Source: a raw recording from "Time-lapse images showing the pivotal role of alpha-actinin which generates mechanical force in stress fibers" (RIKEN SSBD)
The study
The authors use mouse C2C12 myoblasts expressing either an shRNA against all four isoforms of the actin crosslinker alpha-actinin (knockdown, although those files are named actKO) or a non-targeting shRNA. Recordings include confocal time-lapse of stress fibers, FRAP of GFP-actin, and phase-contrast migration movies on glass or 2.3 kPa polyacrylamide gel.

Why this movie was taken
It is one of several single-cell migration recordings, collected to compare control and knockdown cells on the two substrates. This is a non-targeting control on fibronectin-coated glass, seeded sparsely and grown overnight. Grey is phase contrast (Nikon BioStation IM, 37 C, 5% CO2), with no fluorescent marker. Single panel; 25 frames, 10 min apart, 0 to 240 min; 0.441 µm per pixel, field 353 x 265 µm. No stimulus or drug is recorded. Of 7 focal planes 2 µm apart, the same one is shown throughout, so features at other heights may be blurred. Contrast is fixed, so bright halos can clip; there is no drift or background correction. Whole-field brightness changes are probably instrumental, and stationary blurred rings or shading probably out-of-focus material or optics (both inferred).

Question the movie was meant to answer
How do the shape and position of a control cell on glass behave over 4 h?

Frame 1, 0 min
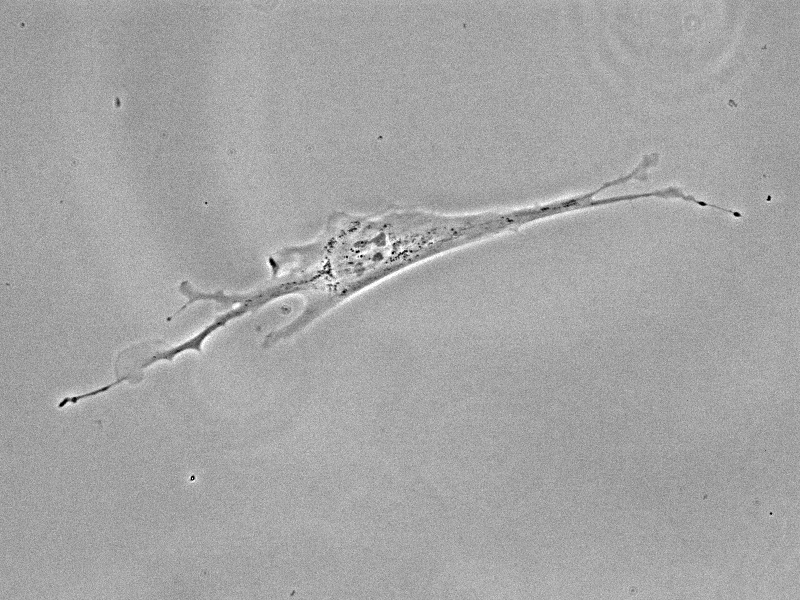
This is a single C2C12 myoblast, a mouse muscle precursor, held to fibronectin by integrin adhesions. In such cells, Arp2/3-driven actin growth pushes out thin lamellipodia, while myosin II pulls on stress fibers anchored at adhesions. Alpha-actinin crosslinks those fibers and helps link them to adhesions, so it should affect how tension is built and passed to the substrate. This control cell still has alpha-actinin, and glass is too stiff to yield, so the movie sets a baseline for how a cell extends, releases and moves its body when traction is well resisted. Phase contrast shows none of these proteins directly.

The cell is now strongly stretched, about 300 µm tip to tip, with its nucleus and dark nucleoli in the broad middle and dark granules, probably lysosomes or lipid droplets, packed around it and extending into both arms. The smooth concave lower edge and the scalloped left arm suggest contractile tension between anchored points. Both arms fork, and a faint, thin fan near the left tip looks like a lamellipodium. The thread-like, beaded ends resemble retraction fibers, so both tips may have pulled back recently. With protrusion-like structures on both sides, no front can yet be assigned.

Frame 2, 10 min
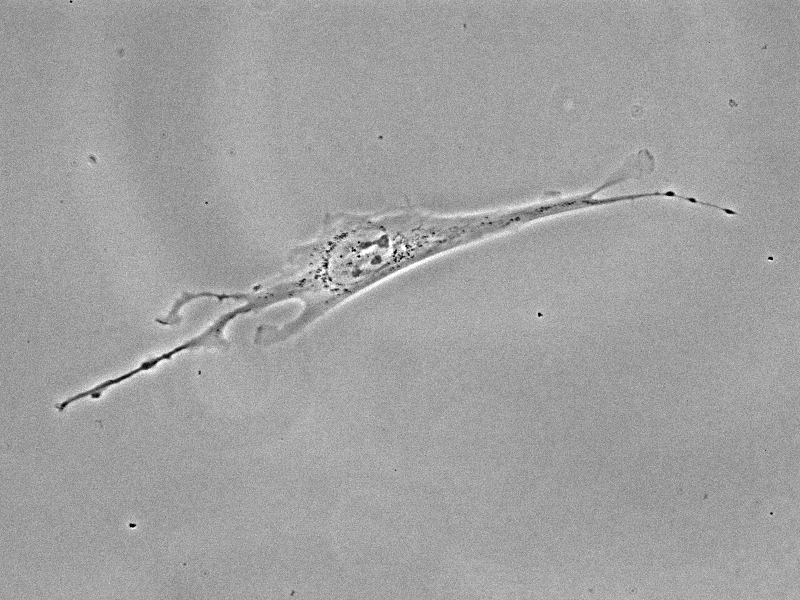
The cell is rebuilding its edges while its far anchors and body stay almost still. On the left arm, the faint fan has gone within 10 min and the scalloped edge has been drawn into a straight, narrow cable. Its tip holds, so the adhesion there still resists the pull, probably from actomyosin tension, although loss of the side attachments alone could also straighten the arm.

New spreading appears elsewhere. The upper right branch now ends in a broader, thin fan, and the short lower left process has widened at its tip, both consistent with branched-actin growth. The left side branch has lost its outer knob and now bends toward the end of its former thread, so it may have regrown along that still-attached fiber.

The right thread has thinned further into beads and its end has drawn in by only a few micrometers, supporting the retraction-fiber reading. With the nucleus hardly displaced and spreading at both ends, the cell remains in a tug-of-war.

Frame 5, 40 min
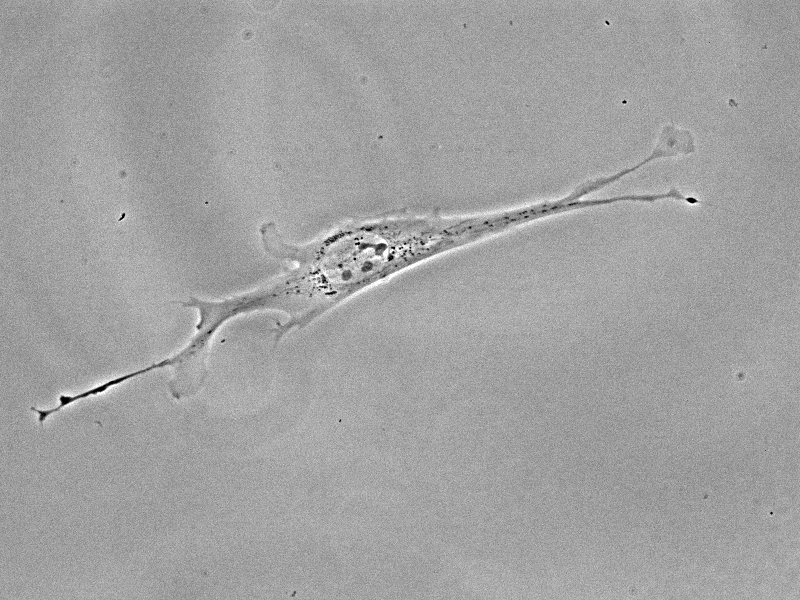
The cell is replacing its edges at both ends while its body barely moves. The beaded right thread draws in steadily, about 18 µm in 30 min, and its beads gather into one terminal knob, as expected of a retraction fiber whose adhesions yield one after another. The branch beside it collapses to a ragged strip, then regrows about 20 µm beyond its earlier reach and ends in a new fan, so this end keeps exploring.

The left tip, which I described as holding, has extended about 10 µm, mostly early, and now ends in tiny forked feet; it is not a purely passive remnant. Nearer the body, the side branch and main arm have become joined by a broad web, and granules now lie within it. New thin lobes appear beneath this arm and above the nucleus, while the lower left process shrinks to spikes, probably because its adhesions did not mature.

The nucleus has shifted only a few micrometers leftward, so the opposing pulls remain nearly balanced.

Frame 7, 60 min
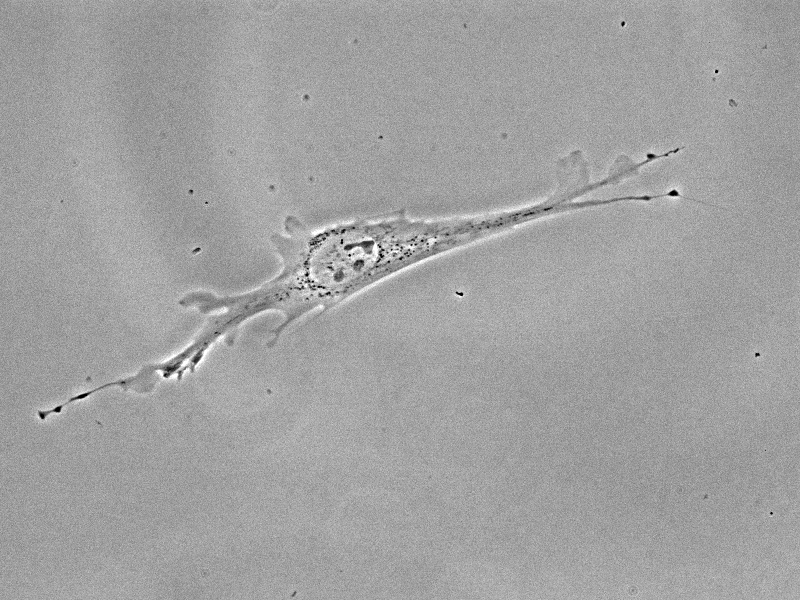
The myoblast is losing hold at its right end and shifting its spreading closer to the body. The fan on the upper right branch has collapsed within 20 min to a beaded thread, while two thin lobes, probably lamellipodia, have opened behind it. On the neighboring branch, the terminal knob draws in about 8 µm by 50 min and then stalls, leaving a fine fiber stretched beyond it, so some adhesion persists there.

On the left arm, spreading and collapse alternate. The thin lobe beneath it folds into dark, ragged spikes by 60 min, as contraction gathers and thickens a poorly anchored sheet; farther out, a dark fork seen at 50 min has given way to a thin fan. The side branch broadens into a lobe, while the far tip loses its feet but retreats only about 3 µm.

The nucleus moves about 5 µm leftward, roughly half of it by 50 min as the right knob draws in and the rest after the knob stalls. This fits weakening pull from the right, though spreading at both ends leaves polarity unsettled.

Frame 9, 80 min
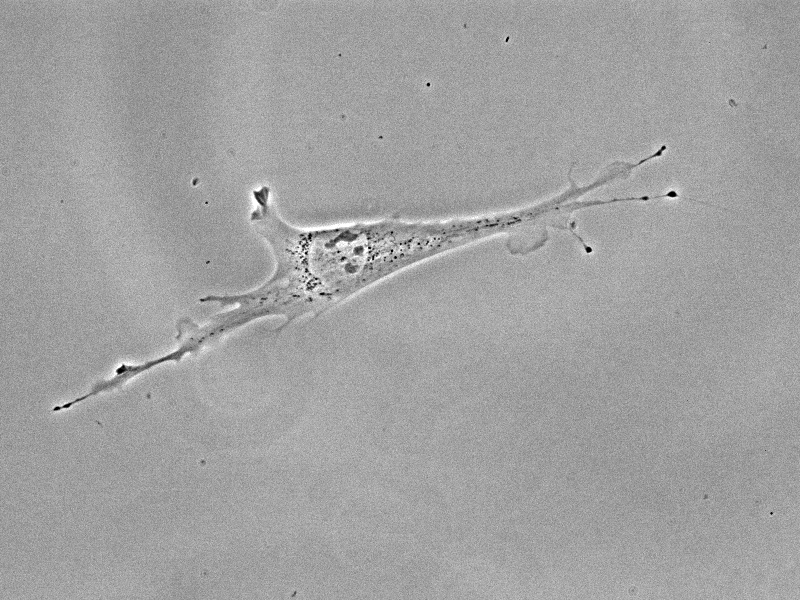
The myoblast is adding a third pole beside the nucleus while its edge elsewhere keeps spreading and collapsing. The small lobe there grows into a paddle by 70 min, then an arm reaching about 19 µm farther. Its smooth, concave flanks suggest that it is anchored and under tension, although its dark, folded end by 80 min may mean the leading sheet is lifting or ruffling.

The neighboring left side branch lengthens about 10 µm, then retracts about 19 µm; the far left tip also loses about 7 µm. On the right, a new lobe beneath the shaft collapses into a knobbed thread as another opens nearer the body. The other right knob holds, so weakening pull from the right cannot fully explain the body's small leftward drift.

The nucleoli turn together by roughly 40°, mostly after 70 min, so the nucleus is rotating. Shifting actomyosin or microtubule forces could provide the torque; neither is visible here.

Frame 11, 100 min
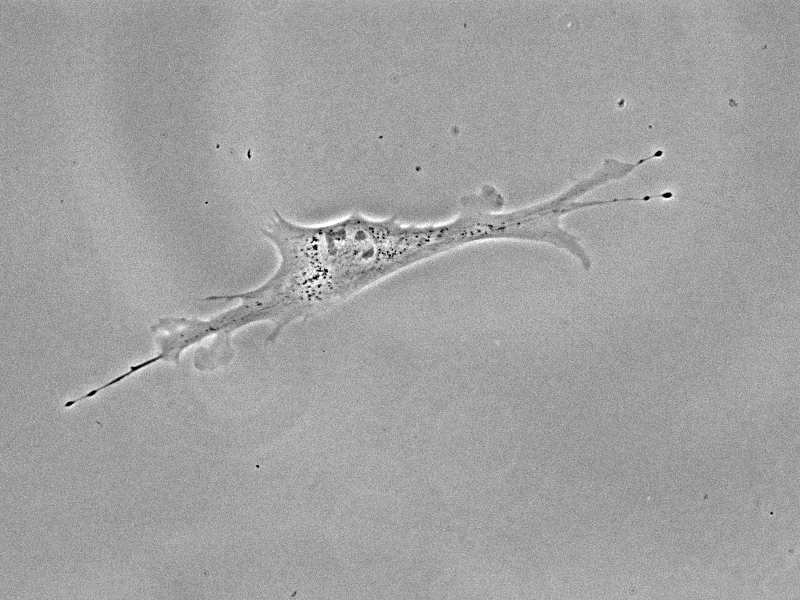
The myoblast abandons its candidate third pole, and its nucleus reverses to move rightward. The arm beside the nucleus draws back about 11 µm by 90 min and then holds as short spikes; this supports the lifting or ruffling reading and shows that the anchorage I suggested was weak.

On the left arm, a broad fan opens by 90 min and then pulls back about 20 µm, leaving a longer beaded thread whose tip yields only about 6 µm. Another thin lobe opens beneath the arm, so protrusion continues as this end loses reach.

On the right, a sheet spreads around and slightly past the knobbed thread beneath the shaft, then narrows into a smooth, curved arm whose tip stays out. New adhesions probably let tension shape it rather than collapse it.

The nucleoli turn another 40° or so by 90 min, then nearly stop as the nucleus moves about 5 µm rightward. Left-side release and firmer right-side grip could explain that shift, but spreading at both ends still leaves polarity unsettled.

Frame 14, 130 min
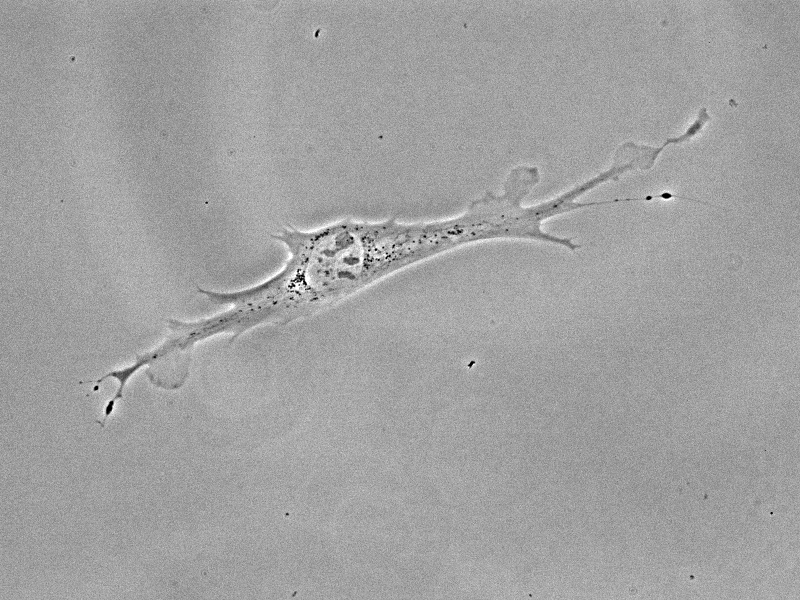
The myoblast re-extends both main arms by growing new sheet along or beyond the beaded threads it had left. At the upper right, a fan replaces the knobbed thread by 110 min, and this branch reaches about 28 µm farther by 130 min, though it has pinched into a narrow neck. On the left, a fan covers most of the thread within 10 min, then gives way to two forked, knobbed feet, which suggests patchy anchorage. Threads still attached to fibronectin may guide this regrowth.

The neighboring right knob holds, but the lower right arm splits, briefly widens, then thins to a spike whose tip swings inward about 10 µm. The firm new grip I inferred there was probably temporary.

The nucleus moves about 6 µm back leftward, mostly by 120 min, while granules gather more tightly on its lower left. Its rotation then reverses: the nucleoli wobble by less than 20° until 120 min, then swing roughly 40° back toward their earlier orientation by 130 min. The torque on the nucleus has therefore probably changed sign, which argues against a single fixed driver. With the farthest growth rightward, nuclear position does not simply follow protrusion, and no stable front has formed.

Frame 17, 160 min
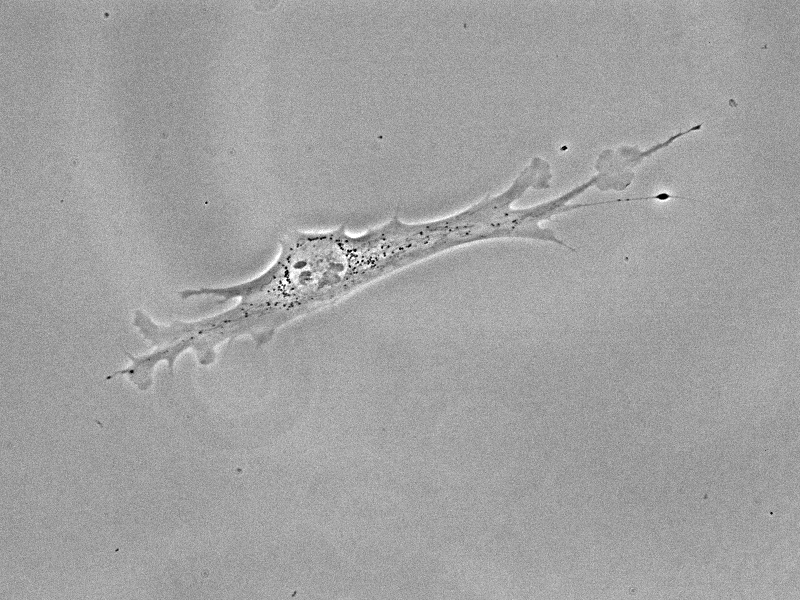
The myoblast shifts its nucleus about 8 µm leftward, mostly between 140 and 150 min, while swapping long reaches for several shorter protrusions. The nucleus moves into the side where granules had been packed, and they now line its left margin more loosely. The nucleoli turn roughly another 125°, mostly by 150 min, in the reversed sense that began after 120 min; their match is least certain between 140 and 150 min. The nucleus has thus unwound its earlier turn and gone past it, probably under uneven actomyosin or microtubule forces whose balance has changed.

The left tip briefly spreads into a fan, then shortens by about 12 µm, mostly after 150 min. Behind it, the side branches lengthen, and lobes beneath the arm fold into dark clumps; one site bears a fresh thin lobe within 10 min, so local collapse does not stop protrusion there.

At the upper right, the tip splits and draws back about 18 µm by 150 min, then partly recovers as a thin spike. The shoulder lobe behind it becomes a tapered branch, so it is probably better anchored. The neighboring beads merge, yet their knob holds. The nucleus moves left as both far tips shorten, so no stable front is established.

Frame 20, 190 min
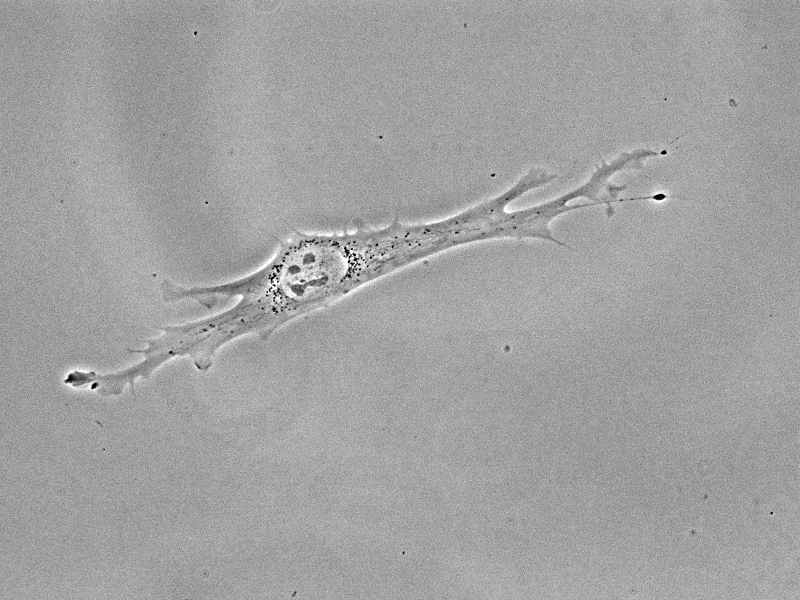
The myoblast trades reach between its ends, gaining on the left and losing on the right, while its nucleus shifts only about 3 µm. The left arm first sends out a thin side lobe, which is gone by 180 min as a fan opens at the tip. The tip ends about 19 µm farther out, mostly after 170 min. Its dark, haloed clump at 190 min is probably thick, folded cytoplasm, so this gain may be poorly anchored; stuck debris is an alternative. The upper side branch lengthens about 8 µm behind a small fan.

At the far right, a fan re-covers the thread by 170 min, turns ragged, then draws back to a knob trailing fine fibers. The shoulder branch persists, supporting firmer anchorage. The old knob also holds, and small lobes sprout along its thread.

The nucleoli turn roughly another 60° at a steady pace, and granules cluster at both nuclear ends. The nucleus can therefore rotate without the body following the advancing left tip.

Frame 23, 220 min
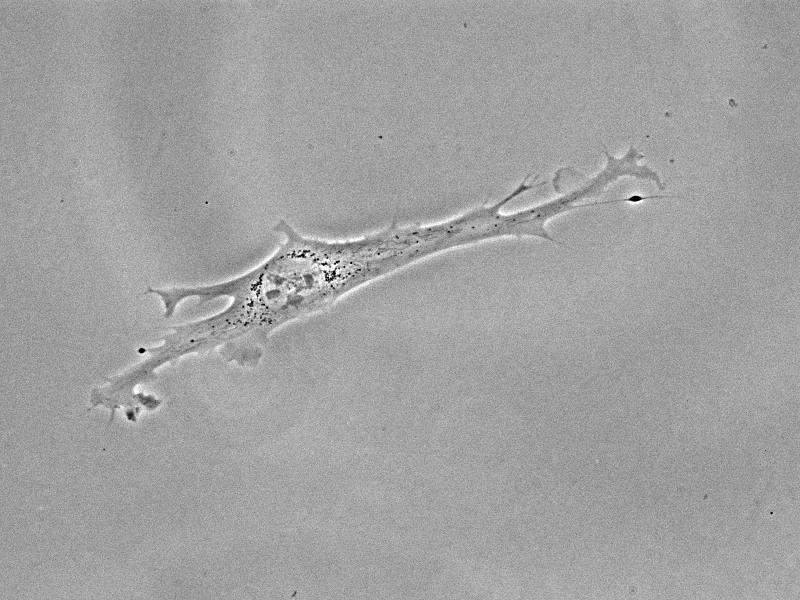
The myoblast now moves its nucleus about 12 µm leftward along its long axis, spread over the whole interval and its largest shift so far. The nucleoli meanwhile turn back by roughly 50°, reversing the sense they had kept since 120 min, so the nucleus translates steadily while its rotation changes direction. The old right knob yields about 10 µm, nearly all after 210 min, so its release may add to the late movement but cannot have started it.

Protrusion does not advance steadily with the nucleus. The left tip's dark clump becomes denser on a thinning stalk, then a broad fan replaces it by 210 min; new dark folds form as that fan retracts about 12 µm. This favors folded cytoplasm over debris. The upper left branch likewise gains about 17 µm, then loses 10.

At the right end, a broad sheet collapses into spiky arms. The shoulder branch thins and frays, weakening my inference of firm anchorage. Fresh lobes near the nucleus and on the right shaft keep polarity unsettled, despite the leftward drift.

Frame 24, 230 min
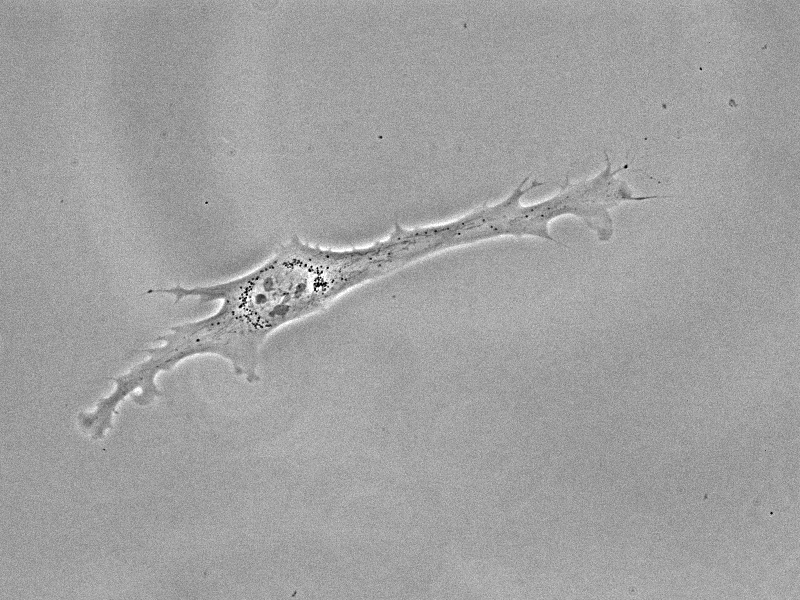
The myoblast keeps carrying its nucleus leftward, about 6 µm in 10 min and slightly faster than before, while the nucleoli turn only about 10°. Translation can therefore proceed as rotation slows, so the two need not share one driver.

This time the left arm lengthens too. Its dark folds are gone, and the arm tapers to a tip about 10 µm farther out with only small lobes behind, which further supports folded cytoplasm over debris. The pale lobe near the nucleus becomes a broad web with concave edges and small feet, probably newly anchored and under tension. The upper left branch loses its lower fork but holds its tip.

At the right end, the outer arm draws back about 15 µm, leaving beaded fibers, while a sheet widens and a new lobe opens beneath it. The old knob has vanished, but a spike still lies along its outer fiber, so the sheet may have absorbed the knob. The right end is still exploring, so this leftward bias is not yet a settled front.

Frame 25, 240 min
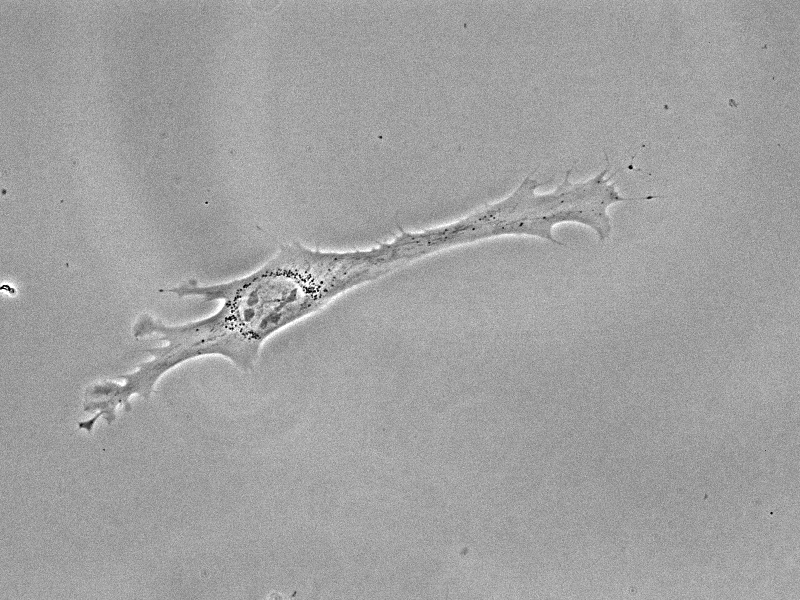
The myoblast continues carrying its nucleus toward the left arm, another 7 µm or so, making roughly 25 µm since 190 min, while the nucleoli again turn only about 10°. Granules now line much of the nuclear margin, both ahead and above.

Protrusion increasingly favors the left. A new thin lobe grows about 14 µm from the main arm, between the upper branch and the tip. The tip splits into a ruffled lobe and a dark, folded foot, with almost no net gain in reach, while the upper branch draws in about 5 µm. The web beneath the nucleus loses its small feet, so the new anchorage I inferred was mostly short-lived.

At the right end, the sheet draws back to scalloped edges and its lower lobe narrows to a point, leaving beaded threads on the fibronectin. Rightward grip is probably yielding. Four hours end with a leftward-biased cell, though one still stretched between both ends, so a lasting front is unproven.

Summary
This C2C12 myoblast is stretched between integrin-based anchors on fibronectin, where presumed actin-driven sheets compete with presumed actomyosin pull. From 0 to 160 min, lobes and fans at both ends and along the arms opened and collapsed within 10 to 30 min, leaving beaded threads that often supported regrowth. A third pole beside the nucleus grew at 70 to 80 min and was abandoned by 100. The nucleus drifted left with a brief reversal near 100 min, so the opposing pulls were roughly balanced. It also rotated, first one way and then, after 120 min, the other.

After 190 min, the nucleus moved about 24 µm leftward in 50 min, just over half of its roughly 44 µm net shift. The right end lost its old knob by 230 min and pulled back to scalloped edges by 240. Yet the left tip ended only about 13 µm from where it began, so the nucleus mainly moved within the cell's existing reach. Alpha-actinin, myosin and adhesions were not visible, so force-based explanations are inferred.

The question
Partly answered. Over 4 h this control cell keeps an elongated, branched, multipolar shape while its protrusions turn over continually (0, 60, 130 and 190 min). Its reach falls from about 310 µm to about 260 µm between the main ends, or about 275 µm including the remaining right thread (0 versus 240 min). Its nucleus is persistently displaced only late (190 to 240 min), while the right end shortens and the left tip makes little net progress. The cell is therefore dynamic but not clearly migrating with a stable front. Two other control recordings also show lobes and threads turning over, but include broader, more compact cells, so this cell's great length may not be typical. One cell cannot define control behavior or show what alpha-actinin contributes; more controls and matched knockdown cells are needed.

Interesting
1. The nucleus rotates back and forth: the nucleoli turn about 95° from 60 to 100 min, swing roughly 225° the other way from 120 to 190, then about 50° back by 220. Leftward translation continues through the second reversal and after rotation nearly stops, so separate drivers may act. In migrating fibroblasts, dorsal actin cables linked through the LINC complex move the nucleus (PMC8043254); in neurons, nesprin-2 coordinates the opposing motors kinesin-1 and dynein on it (PMC11310688), so a shifting balance of motors is one guess for the reversals. The reversals are fairly certain; the total depends on matching nucleoli every 10 min, least surely from 140 to 150. Faster imaging with labeled chromatin, plus dynein, LINC-complex or myosin inhibition, would test this.

2. New sheets repeatedly grow along beaded threads (notably 100 to 130 min). Attached fibers may preserve a path for regrowth. I am moderately sure of the pattern, not of guidance. Label actin and paxillin, then cut threads by laser and compare regrowth directions.

3. Many dark granules travel with the nucleus: about half to two-thirds of those countable stay at its margin throughout its 44 µm shift, with only a modest rise by 240 min, while a similar number remain along the right shaft. Microtubule tethering near the nucleus could explain this; bulk flow of the surrounding cytoplasm is an alternative. Granule identity is unknown. LysoTracker and lipid dyes with nocodazole would discriminate.

